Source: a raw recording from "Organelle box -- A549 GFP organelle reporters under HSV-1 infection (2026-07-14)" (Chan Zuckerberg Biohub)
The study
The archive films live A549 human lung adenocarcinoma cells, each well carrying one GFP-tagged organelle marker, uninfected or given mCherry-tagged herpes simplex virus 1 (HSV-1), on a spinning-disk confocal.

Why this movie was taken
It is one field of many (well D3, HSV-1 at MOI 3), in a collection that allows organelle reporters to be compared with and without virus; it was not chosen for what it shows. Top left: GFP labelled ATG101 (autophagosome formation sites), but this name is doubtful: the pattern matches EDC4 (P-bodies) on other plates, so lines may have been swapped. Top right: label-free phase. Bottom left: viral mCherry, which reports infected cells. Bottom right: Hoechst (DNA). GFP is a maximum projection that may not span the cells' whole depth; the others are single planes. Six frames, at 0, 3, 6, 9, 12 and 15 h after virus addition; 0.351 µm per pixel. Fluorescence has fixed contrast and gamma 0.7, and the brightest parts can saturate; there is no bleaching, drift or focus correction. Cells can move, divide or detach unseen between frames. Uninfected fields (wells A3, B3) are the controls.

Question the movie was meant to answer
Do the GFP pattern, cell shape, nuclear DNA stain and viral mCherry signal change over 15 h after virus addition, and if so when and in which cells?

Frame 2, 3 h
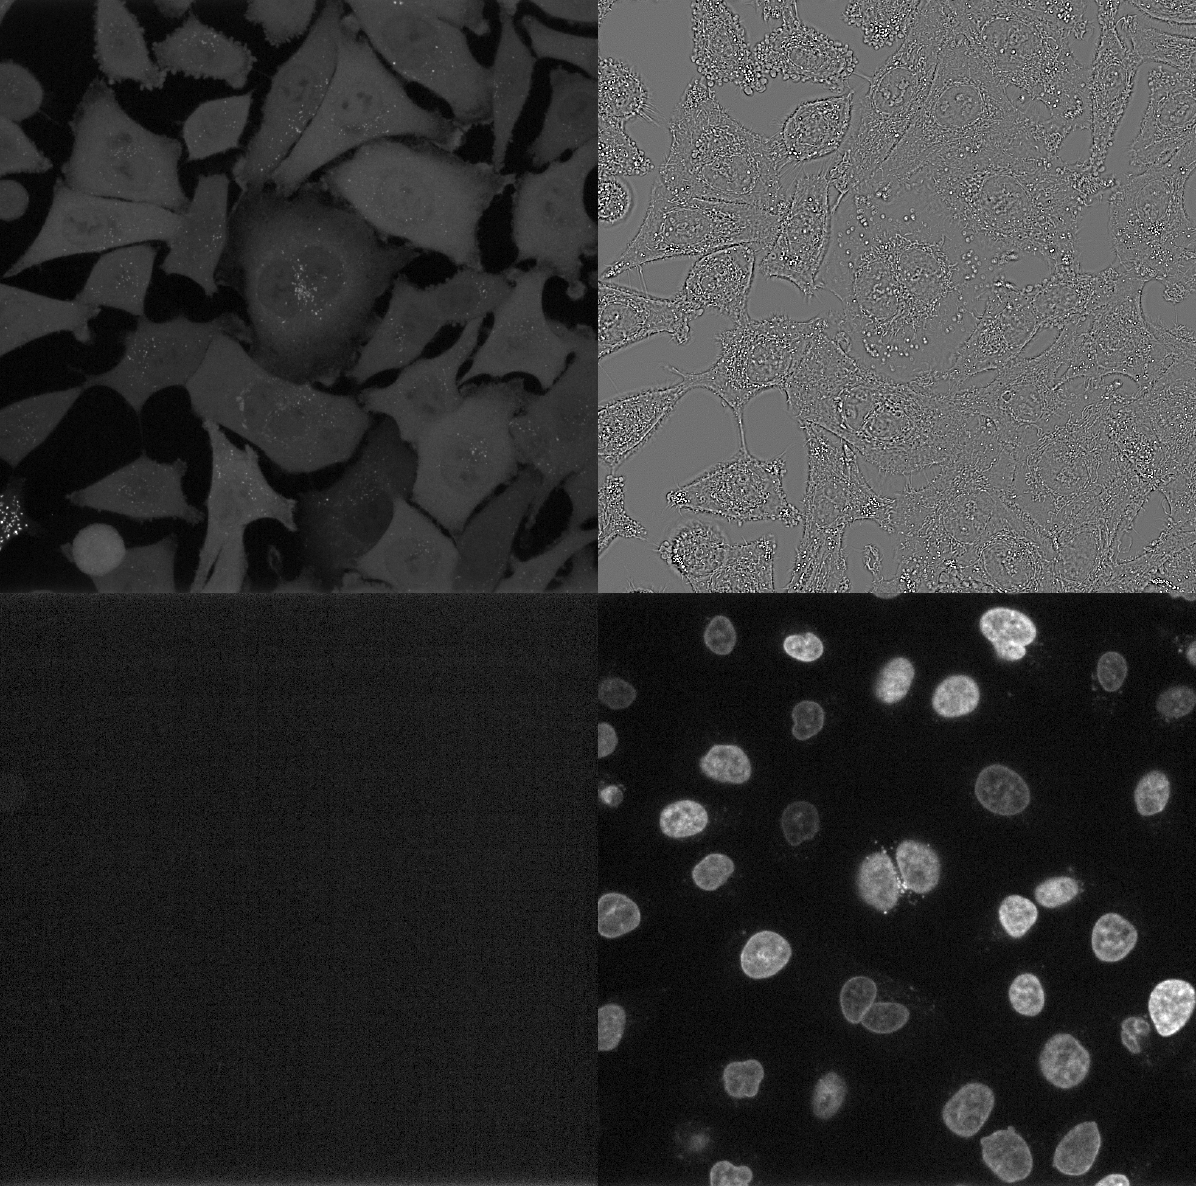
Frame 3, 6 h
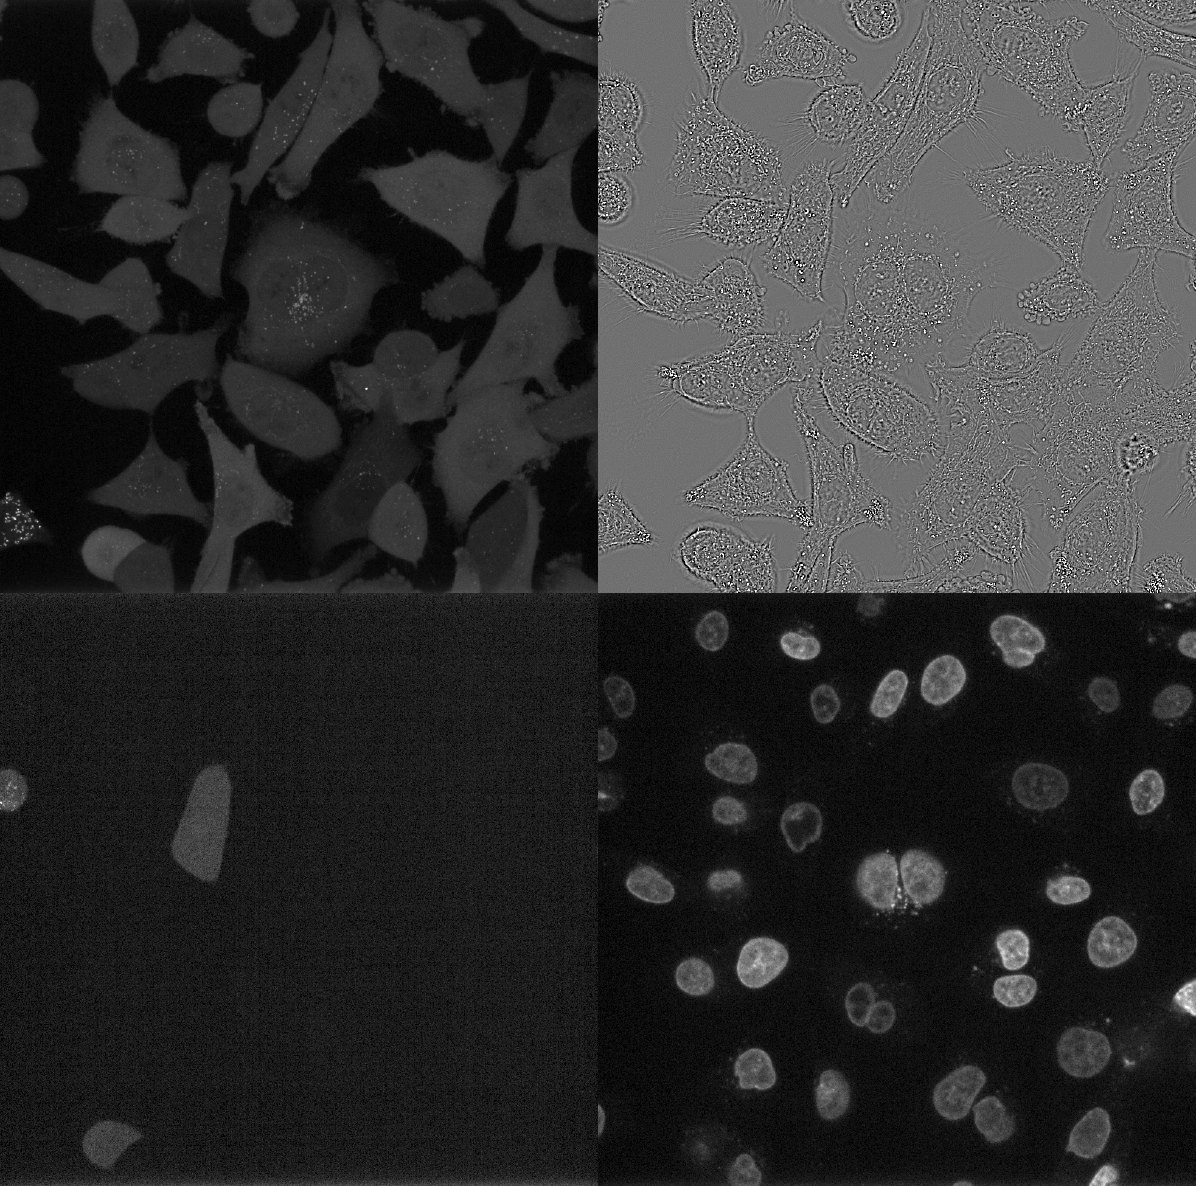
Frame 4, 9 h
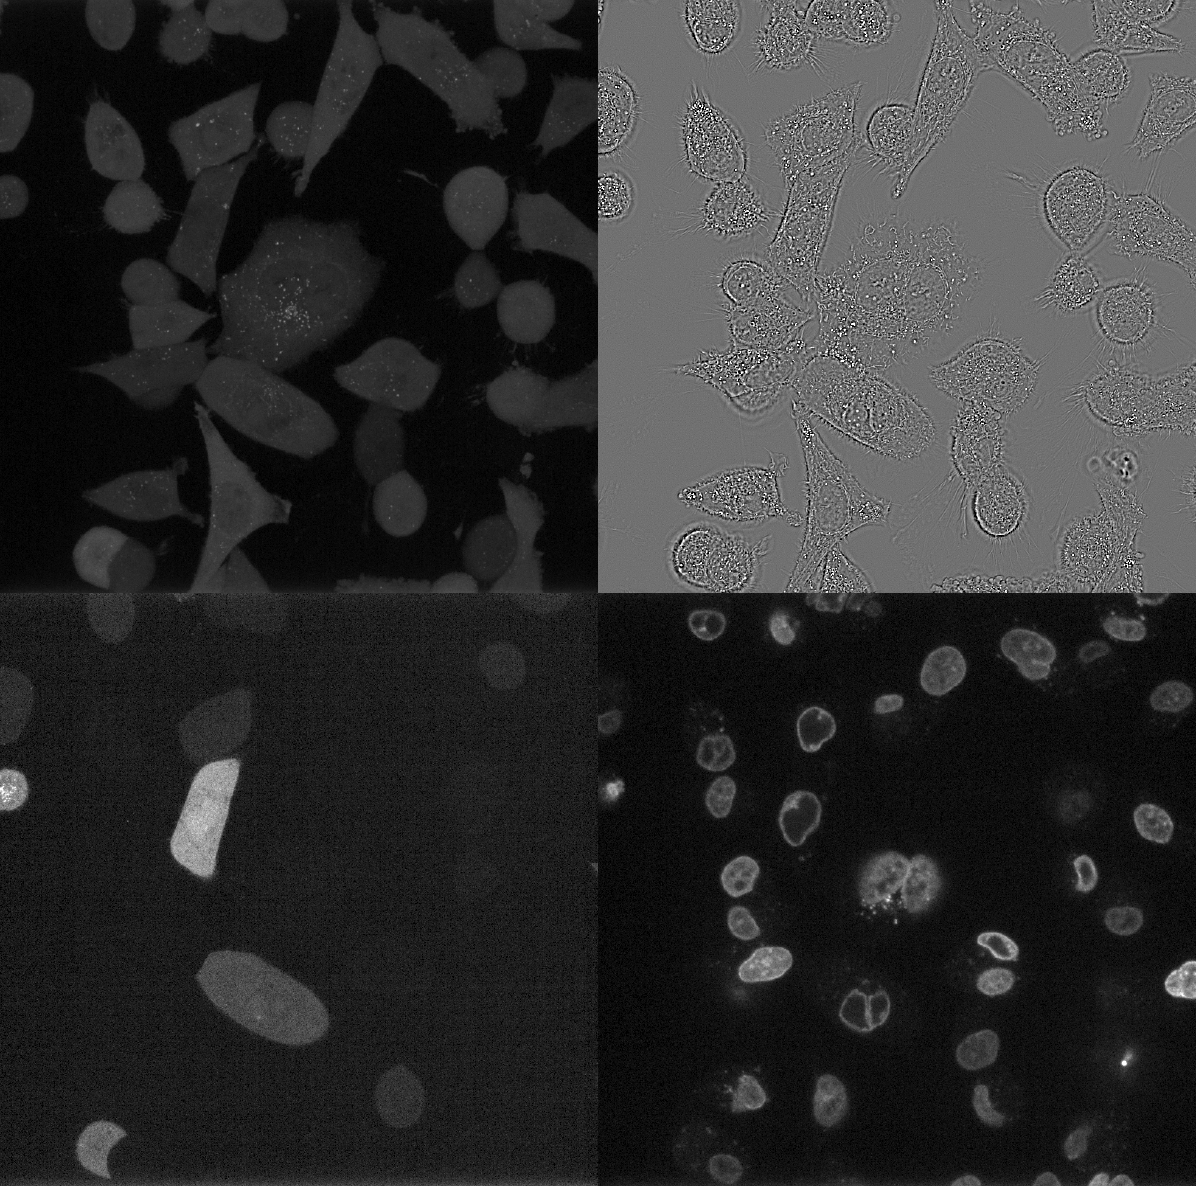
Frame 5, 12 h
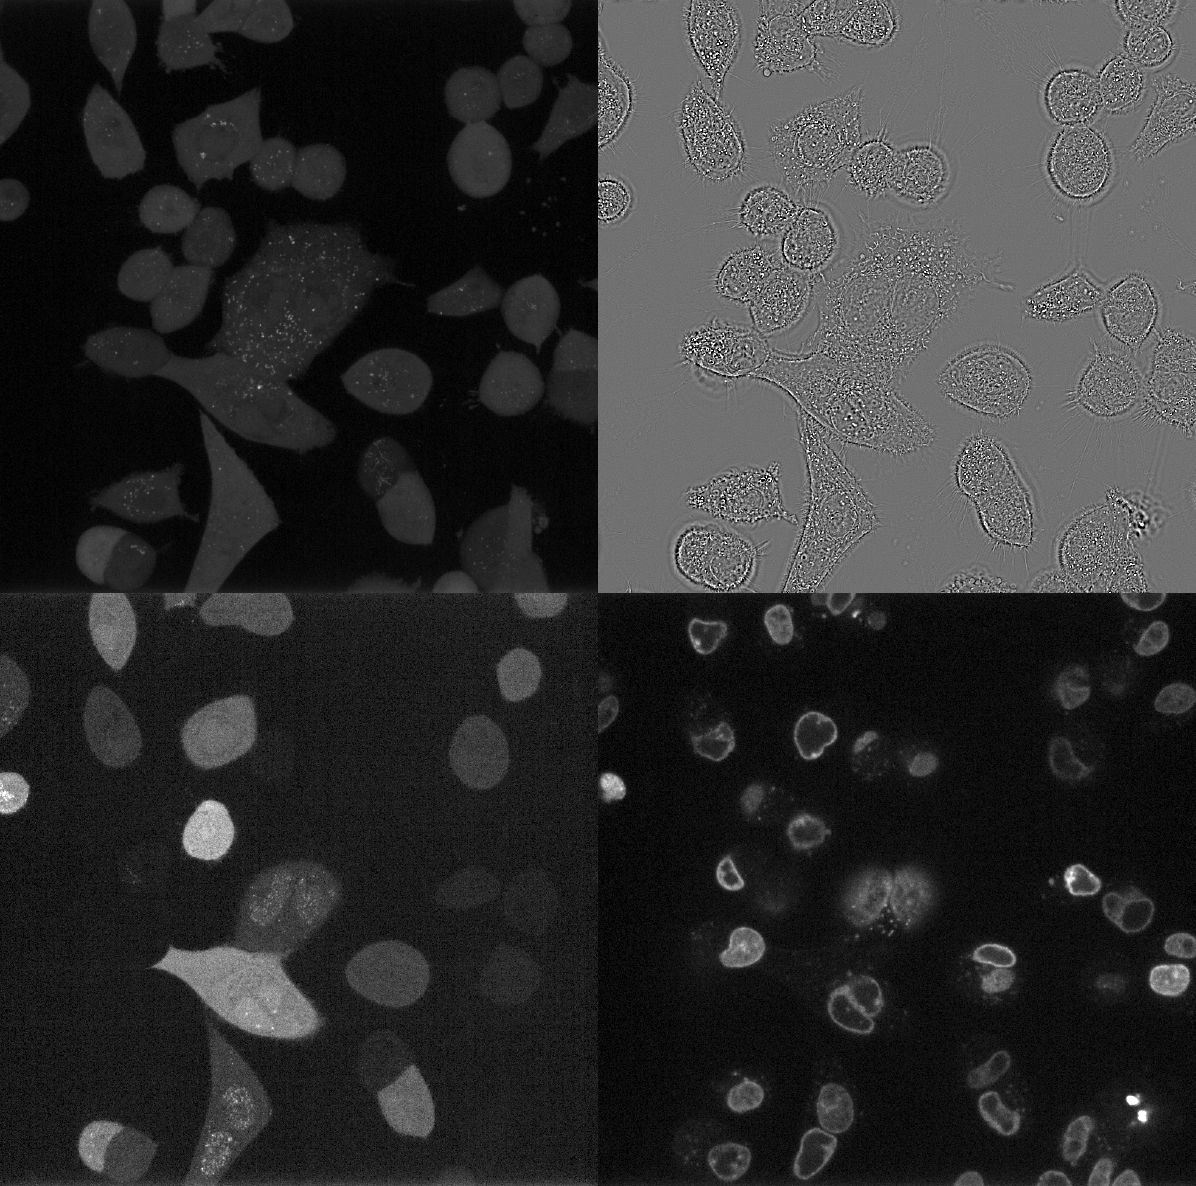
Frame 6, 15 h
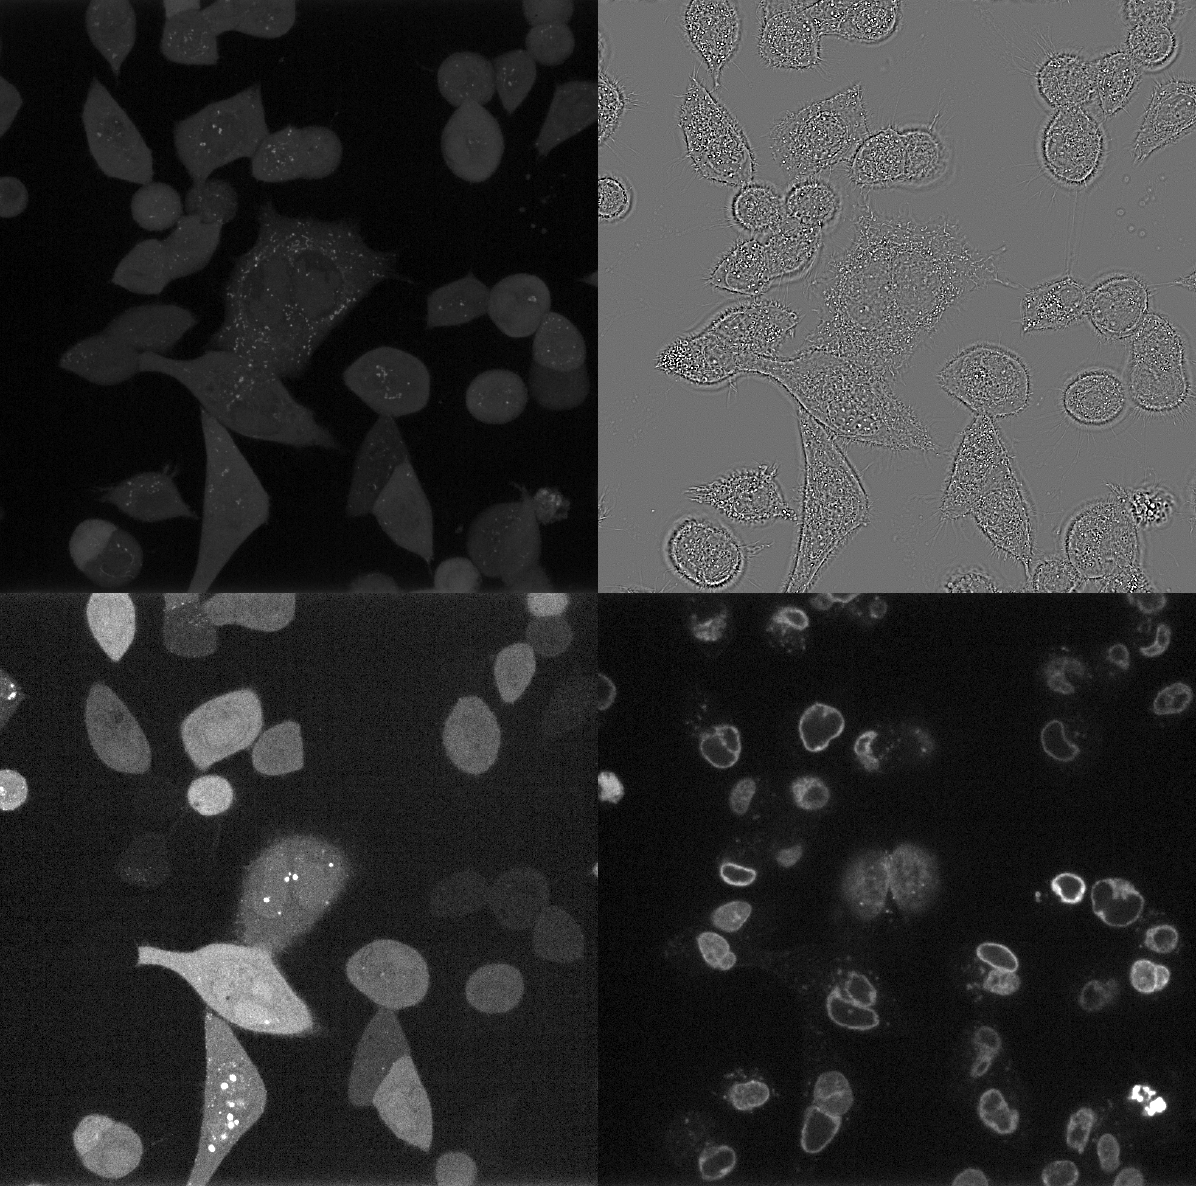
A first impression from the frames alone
Many fine nuclear mCherry specks become a few large bright foci within 3 h, without a chromatin rim in the central cell. Seen: at 12 h both nuclei of the central cell and the nuclei of the triangular cell carry many fine specks. At 15 h a few much brighter foci replace them while diffuse mCherry rises. The central nuclei never hollow out, and the triangular cell has foci over a rimmed and an unrimmed nucleus. Inference: small condensates or assembly sites merged, or a few outgrew the rest, or an aggregation-prone tagged protein precipitated. Viral replication compartments are known to displace chromatin as they grow, so foci this conspicuous without a rim may not be ordinary large compartments.

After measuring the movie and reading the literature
Faint viral specks give way to bright foci
In some herpes-infected cells, faint specks of viral fluorescence in the nucleus give way within three hours to much brighter spots, much like the published clumping of tagged viral capsid protein; most speckled nuclei did not do this in any one interval.

When herpes simplex virus makes its late proteins, capsid components gather in the nucleus. The tests that would show what these foci are (naming the tag, co-staining, z-stacks, imaging every few minutes, electron microscopy) cannot be run on these files, so cause and mechanism remain untested. One part of the first reading also came out against it.

What is seen is brightening. In the central cell, faint specks at 12 h (brightest 176) give way to bright foci at 15 h (685); the triangular cell does likewise. Spots above 400 rise in six of six cells chosen across four infected movies. No spot appears in 14 frames of two uninfected movies. Summed spot signal at least doubles in the two named cells, so the foci hold more than the detected specks did.

What is not shown is many becoming few. With frame-by-frame noise thresholds counts fell in five of six cells, but with a fixed threshold in only one or two of six, rising in the others; haze and noise do not account for this. Merging therefore fails as a general rule, though in the central cell a few bright foci do come to hold most of the spot signal.

Because those cells were picked by eye, I followed every speckled nucleus. Nine of 55 nucleus-intervals gained a bright focus in the next 3 h, against eight of 572 unspeckled ones, which include uninfected nuclei; 46 of 55 did not convert, and eight of 17 conversions had no specks detected beforehand. Bright foci mark 15 of 110 infected nuclei in the last frames. So specks raise the odds of foci, but this is a minority path, and saturation hides foci in the brightest cells.

The absent chromatin rim is probably unrelated. The central nuclei do not hollow out in this plane, although their Hoechst softens. Foci-bearing nuclei were rimmed in 18 of 28 cases, others in 50 of 88, by rough segmentation, so the foci need not be replication compartments.

The likely identity is known. Nagel and colleagues saw nuclei of HSV-1 with fluorescent VP26 pass from single specks to grainy to aggregated over hours, the aggregates lacking ICP8 and PML and often capsids; a review calls them dead-end assemblons. Against this, red tags aggregate less, and one cell's foci later lose summed signal, although leaving the plane or saturation could do that.

The images are single planes, so projection or averaging did not make the foci; a changed slice could contribute in the central cell. What remains new is small: following living A549 cells through the change, and one cell whose rimmed and unrimmed nuclei change in the same interval. It could be two overlapping cells.

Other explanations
(1) Capsid clusters or true assembly sites, about 13%. For: specks often come first. Against: EM of comparable foci showed amorphous material without capsids, in another virus strain and cell type. (2) Replication compartments, or another viral condensate, carrying the tagged protein, about 15%. For: nuclear, late; broad faint mCherry domains coexist with the compact foci in D3_6. Against: compact, in rimmed and unrimmed nuclei, no consistent Hoechst exclusion (central: 6 of 8 foci have MORE Hoechst than their surround; most triangular ones have less). (3) Different optical slice, about 5%. For: one plane, softened central Hoechst, nuclei move. Against: brightening in 6 of 6 chosen cells in four movies. (4) Aggregates of mCherry itself, about 2%. Against: many of the brightest cells lack resolvable foci, though saturation could hide them. Merging, selective growth, and new foci forming beside old specks cannot be separated at 3 h spacing; rising counts at fixed threshold in 4 of 6 cells speak against merging as the general rule.

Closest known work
Nearest: PMC3432071 (Nagel 2012), opened. Same: HSV-1 with fluorescent VP26; nuclei single, grainy or aggregated; aggregates rise over 4-12 h. Differs: fixed Vero/RPE cells, known tag, populations; no rim comparison in the passages read. 
PMC4664988 (2015 review), opened: assemblons as dead-end capsid-protein aggregates, also with wild-type virus; mCherry-VP26 pseudorabies virus aggregates less. Differs: its own data are PRV fixed at 6 h. 
PMC8673650, opened: HSV-1 VP26-mCherry with Hoechst in live Vero cells at 4, 8, 12 h; capsids in chromatin-poor regions. Differs: capsid motion, no coarsening in the passages read. 
PMC5773220, opened: mCherry-VP26 HSV-1, incoming capsids. 
Not opened, abstracts only: PMC2913958 (VP26 mutant, nuclear capsid aggregation), PMC8123221 (ICP4 condensates). 
Left as new: only following individual live A549 cells through the change, with rough counts.

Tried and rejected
Rejected: haze or noise hiding the specks; a virus-independent signal (0 of 14 control frames); a one-off event. Withdrawn: 'many become few' as a general statement. A first unselected test found only 2 nuclei and missed both named cells, so it does not count; of those two, one gained a >400 peak (668) and one did not (375). Its replacement finds the named cells. Weak: nuclear segmentation splits, merges and mismatches nuclei; rim table indicative only; whole-panel low-threshold counts include noise and bright-cell edges. Processing: mCherry and Hoechst are single planes, not projections or averages, so projection cannot make the foci, but one plane can miss or swap them. Gamma was inverted; saturation and downsizing inflate spot size and cap peaks. Excerpting: six cells were picked by eye, hence a check. One script printed nothing and was rerun.

